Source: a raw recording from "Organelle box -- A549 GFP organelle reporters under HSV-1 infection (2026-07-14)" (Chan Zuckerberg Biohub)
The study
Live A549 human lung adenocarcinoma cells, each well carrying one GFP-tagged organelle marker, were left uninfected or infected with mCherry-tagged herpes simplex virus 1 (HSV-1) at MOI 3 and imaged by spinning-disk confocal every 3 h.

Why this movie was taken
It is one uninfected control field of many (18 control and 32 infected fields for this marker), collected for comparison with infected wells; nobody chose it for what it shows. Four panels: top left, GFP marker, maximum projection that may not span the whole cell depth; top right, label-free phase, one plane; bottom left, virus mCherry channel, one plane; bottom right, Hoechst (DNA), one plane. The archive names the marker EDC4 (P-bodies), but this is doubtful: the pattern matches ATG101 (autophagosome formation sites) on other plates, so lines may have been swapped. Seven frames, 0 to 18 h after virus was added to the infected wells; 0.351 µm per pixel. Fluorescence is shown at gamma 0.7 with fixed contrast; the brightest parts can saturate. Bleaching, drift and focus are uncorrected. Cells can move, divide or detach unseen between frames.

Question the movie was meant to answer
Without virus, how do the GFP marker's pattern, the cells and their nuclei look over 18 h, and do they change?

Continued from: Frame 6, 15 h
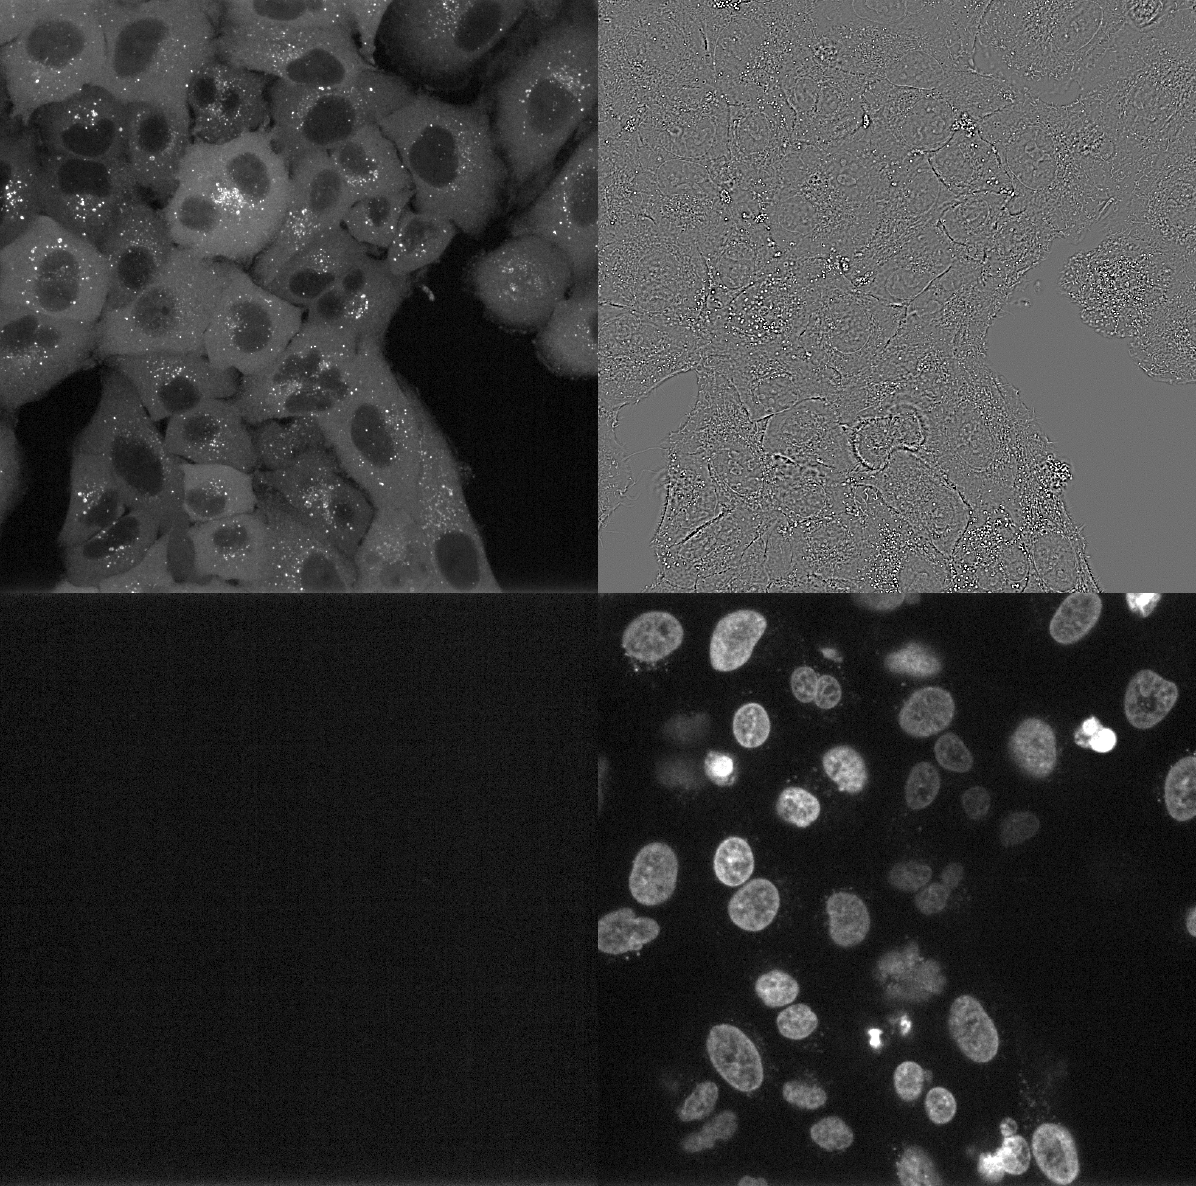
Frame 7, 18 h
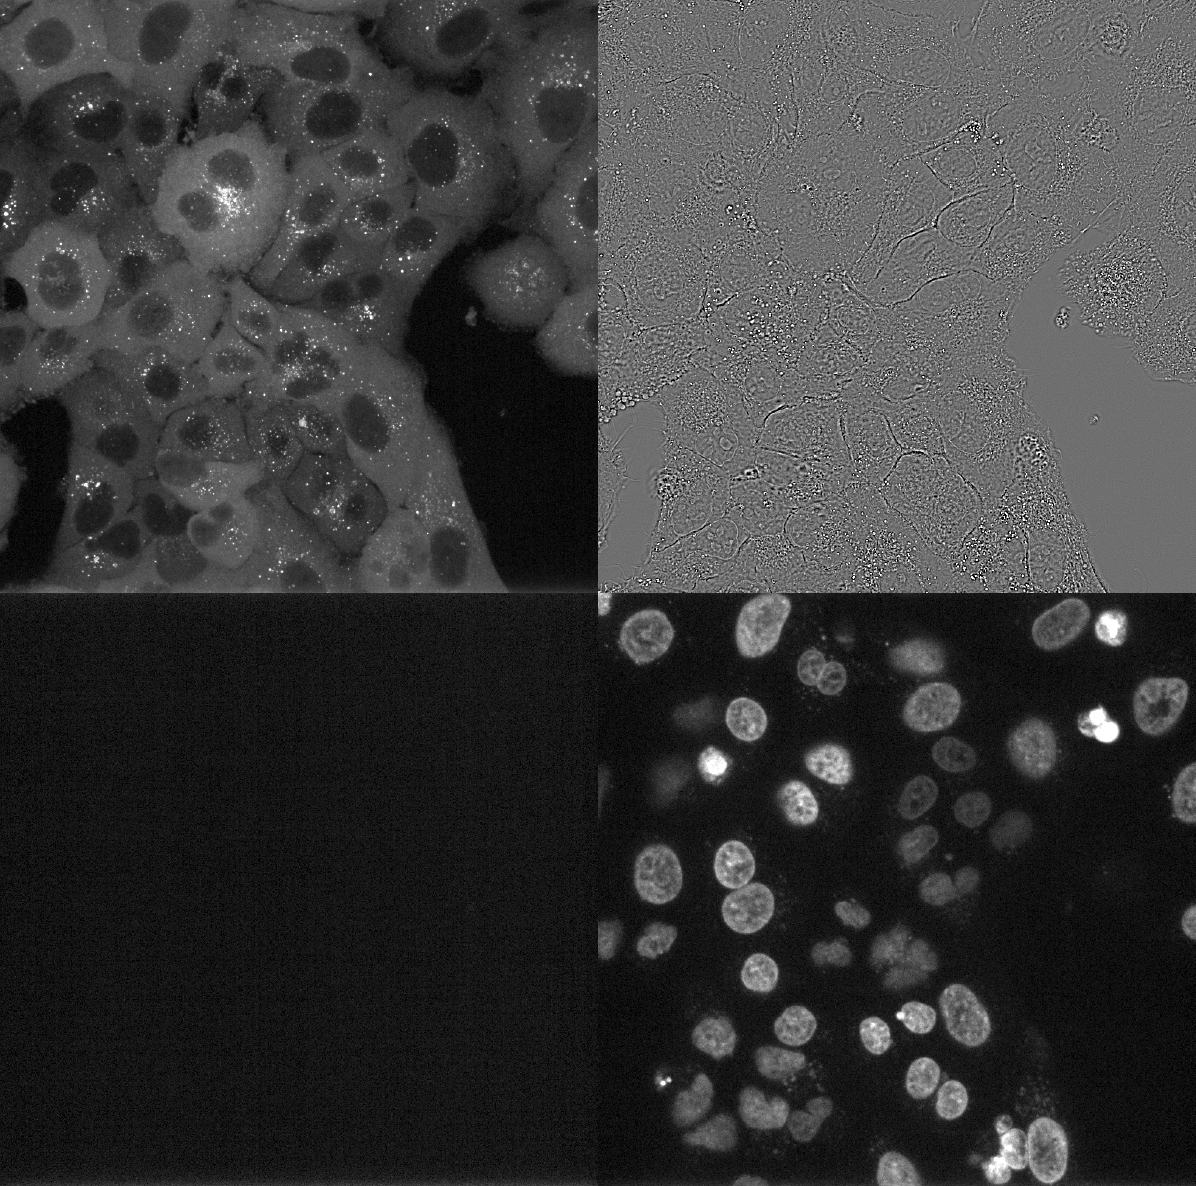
The A549 island keeps proliferating, and recent divisions are finishing. The anaphase/telophase cell is now two flattened daughters with rounded, decondensed nuclei and returned puncta. One daughter has a compact DNA dot beside its nucleus with a bright GFP spot on it, as its mother had from 3 to 12 h. The dot may be an inherited micronucleus or engulfed debris. In other cells autophagosomes and lysosomes surround micronuclei (PMC3967805), which would suit ATG101, but one lineage cannot decide this. Just above, a cell with a single nucleus at 15 h has become two small cells. The large nucleus near the left gap has also become two of roughly half its size, and the lobed nucleus at the upper edge of that gap has probably divided.

The largest cell's two nuclei have drawn closer, from about 21 to 17 µm, within one broad cytoplasm, with puncta still massed between them. This strengthens the case for failed cytokinesis over unfinished division. The daughters of the fragmented-nucleus cell have spread. Those of the multinucleate cell remain divided by a clear boundary, one with a single nucleus and one with two, so that division produced another binucleate cell. Edge cells narrow both gaps.

Without HSV-1, puncta became sparser across the field in the first hours. Since 6 h their density has changed little, and the clearest changes are in single cells, often around mitosis. Pyknotic DNA persists, mCherry remains absent, and the marker's identity stays unresolved.

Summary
These uninfected A549 cells spread, divided and kept assembling a GFP-tagged protein into cytoplasmic puncta around a diffuse cytosolic pool largely excluded from nuclei. Covered area rose from about 61% at 0 h to 85% at 18 h; two islands met by 3 h, and many nuclei looked broader, though focus also changed. Two small rounded cells, probably recent daughters, had flattened by 3 h. A probable post-mitotic cell at 6 h looked binucleate from 9 h onward. By 12 h another cell had divided, and a metaphase cell and a cell with an abnormal nucleus were in mitosis with fewer puncta; both had given daughters with puncta by 15 h. The multinucleate cell also divided between 12 and 15 h, leaving one daughter with a single nucleus and one with two. An anaphase or telophase cell at 15 h was two cells at 18 h.

The largest cell rearranged its puncta from cluster to crescent to scattered spots (0–9 h). It blebbed with condensed chromatin at 12 h, probably in mitosis, and was flat with two nuclei at 15 and 18 h. Most pyknotic bodies persisted, but no death was followed from start to finish.

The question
Without virus, the marker stays cytosolic plus punctate, with puncta often near nuclei, but it is not constant. Detected puncta fall field-wide from about 46 to 31 per 1000 µm² of cell between 0 and 3 h, then stay near 26–31. Three other uninfected fields also fall by 6 h, so an infected well's early fall need not be viral. Recovery from handling is one guess; imaged depth or bleaching may contribute. After that, number and clustering vary mainly between cells, falling in mitosis (12 h) and recovering by 15 h. Diffuse GFP is about 18% dimmer by 6 h, while its sum over the cells hardly changes, so thinning is more likely than bleaching alone. Most nuclei stay smooth and oval, but abnormal ones are common. Cells become more numerous and more closely packed. mCherry stays absent.

The movie answers this partly. The overall pattern is clear, but 3 h gaps hide events, puncta counts depend on a threshold and a projection, one field cannot represent 18, and the marker's identity is unresolved.

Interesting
1. Probable cytokinesis failure: the small binucleate cell (9–18 h) and the largest cell (15–18 h) each keep two nuclei in apparently one cytoplasm. This could generate polyploid cells. Moderately sure. Test: image a membrane and tubulin marker every few minutes, including without Hoechst or laser exposure, since either might contribute.

2. Mitosis may repackage abnormal nuclei: the cell with nuclear fragments (6, 9 h) gives two daughters with mostly single, rounder nuclei (15, 18 h), while the multinucleate cell's four visible nuclei (12 h) become one in one daughter and two in the other. Separate nuclei could have joined one spindle and been re-enclosed together. Fairly sure of both divisions, less of full incorporation, given one Hoechst plane. Test: H2B and lamin imaging in three dimensions, with chromosome counts.

3. Puncta may follow cell structures: in the largest cell they disperse around the nucleus before division (9 h) and mass between two nuclei afterward (15, 18 h), perhaps near centrosomes or Golgi. In another cell a large GFP body sits on a micronucleus-like DNA dot (3–12 h), as it does in one daughter (18 h), perhaps selective autophagy. Both are guesses from single cells. Test: co-image pericentrin, a Golgi marker, cGAS and LC3, depolymerise microtubules, and co-stain DCP1A and ATG13 to identify the puncta.

